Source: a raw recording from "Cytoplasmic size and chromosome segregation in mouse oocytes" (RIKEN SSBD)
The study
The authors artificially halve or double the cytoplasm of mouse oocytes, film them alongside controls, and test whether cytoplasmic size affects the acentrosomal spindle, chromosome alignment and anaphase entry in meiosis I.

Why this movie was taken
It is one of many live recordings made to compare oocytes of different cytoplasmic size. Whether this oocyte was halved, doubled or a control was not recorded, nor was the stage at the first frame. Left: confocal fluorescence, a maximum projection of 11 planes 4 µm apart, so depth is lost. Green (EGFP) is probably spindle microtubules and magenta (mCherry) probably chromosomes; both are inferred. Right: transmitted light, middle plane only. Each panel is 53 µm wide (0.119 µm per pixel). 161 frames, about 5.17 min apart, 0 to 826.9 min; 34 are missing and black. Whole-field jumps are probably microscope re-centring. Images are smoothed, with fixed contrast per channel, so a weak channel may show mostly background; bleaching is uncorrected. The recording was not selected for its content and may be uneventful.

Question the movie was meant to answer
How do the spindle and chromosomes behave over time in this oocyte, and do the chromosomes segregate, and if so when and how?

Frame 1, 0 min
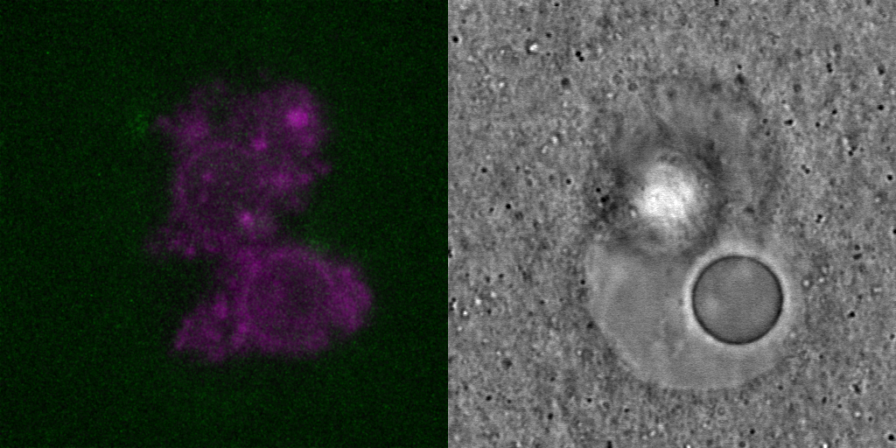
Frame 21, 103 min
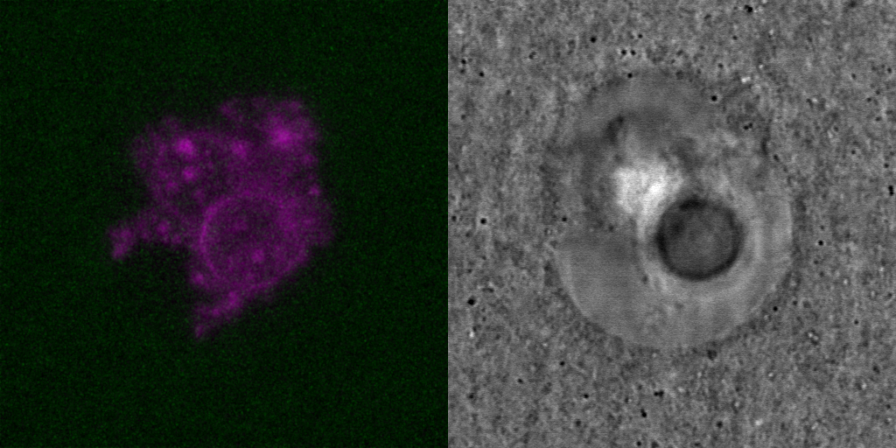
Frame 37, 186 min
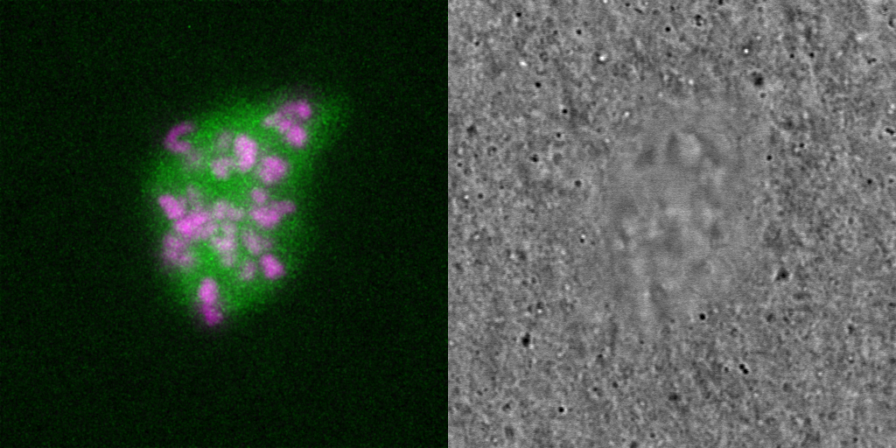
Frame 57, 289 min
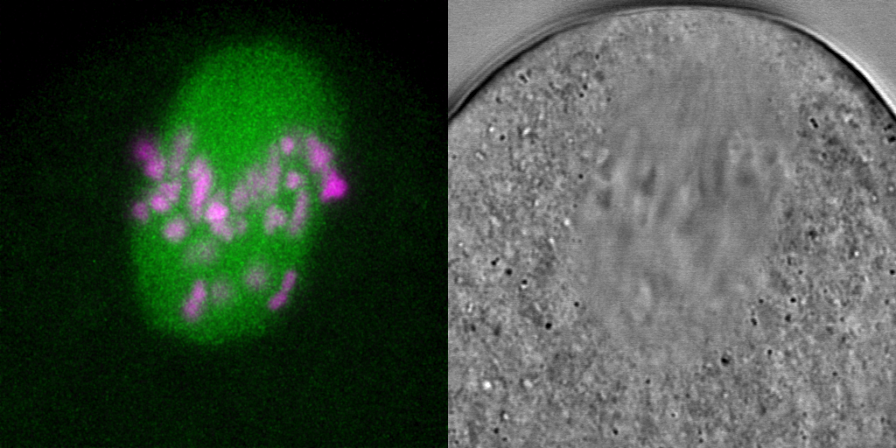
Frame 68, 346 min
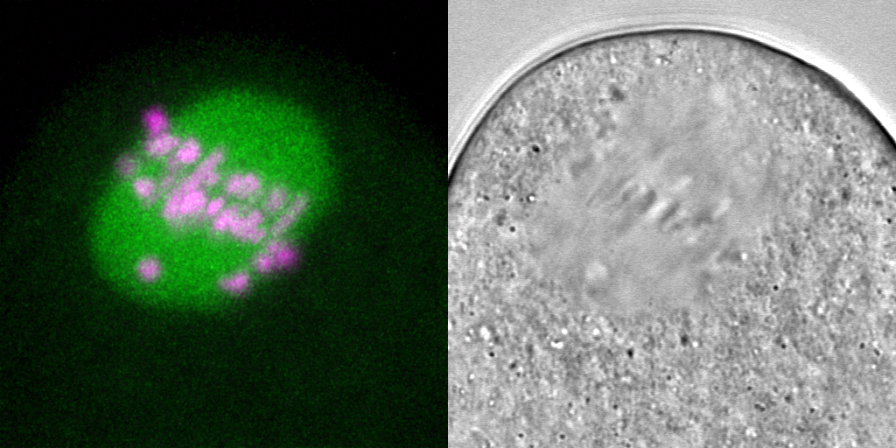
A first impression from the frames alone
Two apposed nuclei probably feed two chromosome sets into one bipolar spindle. Seen: two nucleolus-like bodies, each ringed by its own chromatin territory, sit in a joint clear zone. Its two halves differ in transmitted-light texture up to 114 min. After breakdown, both chromatin masses (still distinct at 140 min) enter a single microtubule array by 165 min. Later, 30 or more bodies are separable on the surface at 212 min and end-on at 563-610 min, where about 20 bivalents are expected in a normal mouse oocyte. Inference: this is probably a fused, double-genome oocyte, so any cytoplasmic-size comparison would also carry a doubled chromosome number. It would also show that two acentrosomal genomes can merge into one bipolar spindle without forming two spindles.

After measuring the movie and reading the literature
Doubled chromosome set shares one oocyte spindle
One filmed mouse egg cell (1 of 4 examined) carries about twice the usual number of chromosomes, possibly because two nuclei met inside it, and it still built a single spindle that divided them into two groups.

What could not be tested comes first: no manipulation record, raw stack, envelope marker or kinetochore marker is available. The origin of this oocyte's chromosomes is therefore inferred; their doubling is measured.

A normal mouse oocyte enters meiosis I with 20 bivalents. One of the four oocytes examined, L34, has about twice that on a single spindle. With one detector applied to all movies, 32 of 34 of its frames contain 32 or more bodies (median 40), against 0 of 110 frames of L17, L15 and L29 (medians 18, 22, 20). Dividing total chromosome signal by that of isolated bodies cancels the display contrast and gives 35 against 18-22. Projection is not the cause: overlap hides bodies, and a single transmitted-light plane shows roughly 35-40 ring-shaped bodies at frame 118, although that detector varies from 31 to 60 with threshold. A coarser scale gives only about 30 in L34 and 14-17 elsewhere. The factor of two is firm; the exact number is not.

Before breakdown there are two equal nucleolus-like bodies, each with a chromatin ring, in a clear zone pinched at first and oval by about 45 min. Chromatin covers 549-706 um2, against 315-354 um2 in two other nuclei. This suggests two germinal vesicles brought together. Two points weaken it: L15 has two nucleoli in one ordinary nucleus, and a measure of lobedness did not separate L34 from single nuclei. A natural binucleate or tetraploid oocyte remains possible. The first reader's texture difference is probably largely depth of focus.

After breakdown one irregular microtubule array forms with a brief side spike, then a smooth large ellipsoid; no second spindle is seen. Anaphase follows about 490-500 min after breakdown and a polar body forms. Both groups contain more bodies than in the other movies at the same setting, but the counts are noisy and uneven between frames (34/24 median), so equal division is not shown.

Nearest opened work: GV-MII oocyte fusion with a bipolar spindle (PMC7253481), and MII-MII fusion with two polar bodies (PMC12800424). The source paper could not be opened, and older germinal-vesicle fusion work was out of reach, so the missing match is weak evidence of novelty. What remains is one oocyte, and a testable idea that nuclei touching before breakdown share a spindle. L34 should not be counted as a plain cytoplasmic-size example unless its record explains it.

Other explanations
1. One normal nucleus with two nucleoli and 20 bivalents: about 3%. Seen in L15, but counts there are about half and chromatin hull about half.
2. About 40 univalents from 20 unpaired pairs: about 2%. End-on bodies are ring-shaped like bivalents, and the post-anaphase total exceeds that of all three other movies at the same settings, where univalents would give a normal total. The post-anaphase counts are noisy.
3. Tetraploid single nucleus, or a naturally binucleate oocyte: about 20%. Fits every count; only the early pinched outline speaks against a single nucleus, and nothing here excludes a natural binucleate oocyte.
4. Projection, detector or contrast artefact: about 2%. Overlap in projection hides bodies and would lower the count; splitting of bivalents raises it, but applies equally to the other three. A single optical plane agrees.

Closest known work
PMC7253481 (opened, passages; same laboratory), nearest: electrofusion of an Ndc80-deleted GV oocyte with an MII oocyte; a bipolar spindle formed around the MI chromosomes in 10 of 10. Same: fused mouse oocytes, live spindle assembly. Different: partners at different stages, and the passages read do not say two GV genomes share one spindle.
PMC12800424 (opened, passages): fusion of two MII oocytes gives two second polar bodies. Same: two oocyte genomes in one cell. Different: spindles already built; separate spindles there are my inference.
PMC4728387 (opened, passages): mouse/pig GV exchange, one genome per cell; mentions earlier Sendai-virus fusion of GV oocytes, which I could not open.
Left as possibly new: live assembly of one MI spindle on a doubled bivalent set after an apparent meeting of two nuclei. Older GV-fusion studies may already show a shared spindle (recollection only).

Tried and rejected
Chromatin lobedness did not distinguish L34 from single nuclei: counts against the two-nucleus reading. Equal division of the doubled set was my first reading from two frames (145-146); all frames and settings do not establish it, and it is withdrawn. Cell size: rim fits in L34 vary from 56 to 72 um because the spindle bulges the surface, and green-edge fits scatter or fail; size undetermined. Other movies fit 54-62 um by fluorescence, while some of their transmitted rim fits failed. Absolute mCherry totals are not used as proof because contrast is set per movie. A counting run returned nothing and was replaced. Lagging chromosomes cannot be judged because early anaphase is end-on. Tests not possible here: manipulation record, 3D kinetochore count, envelope marker.

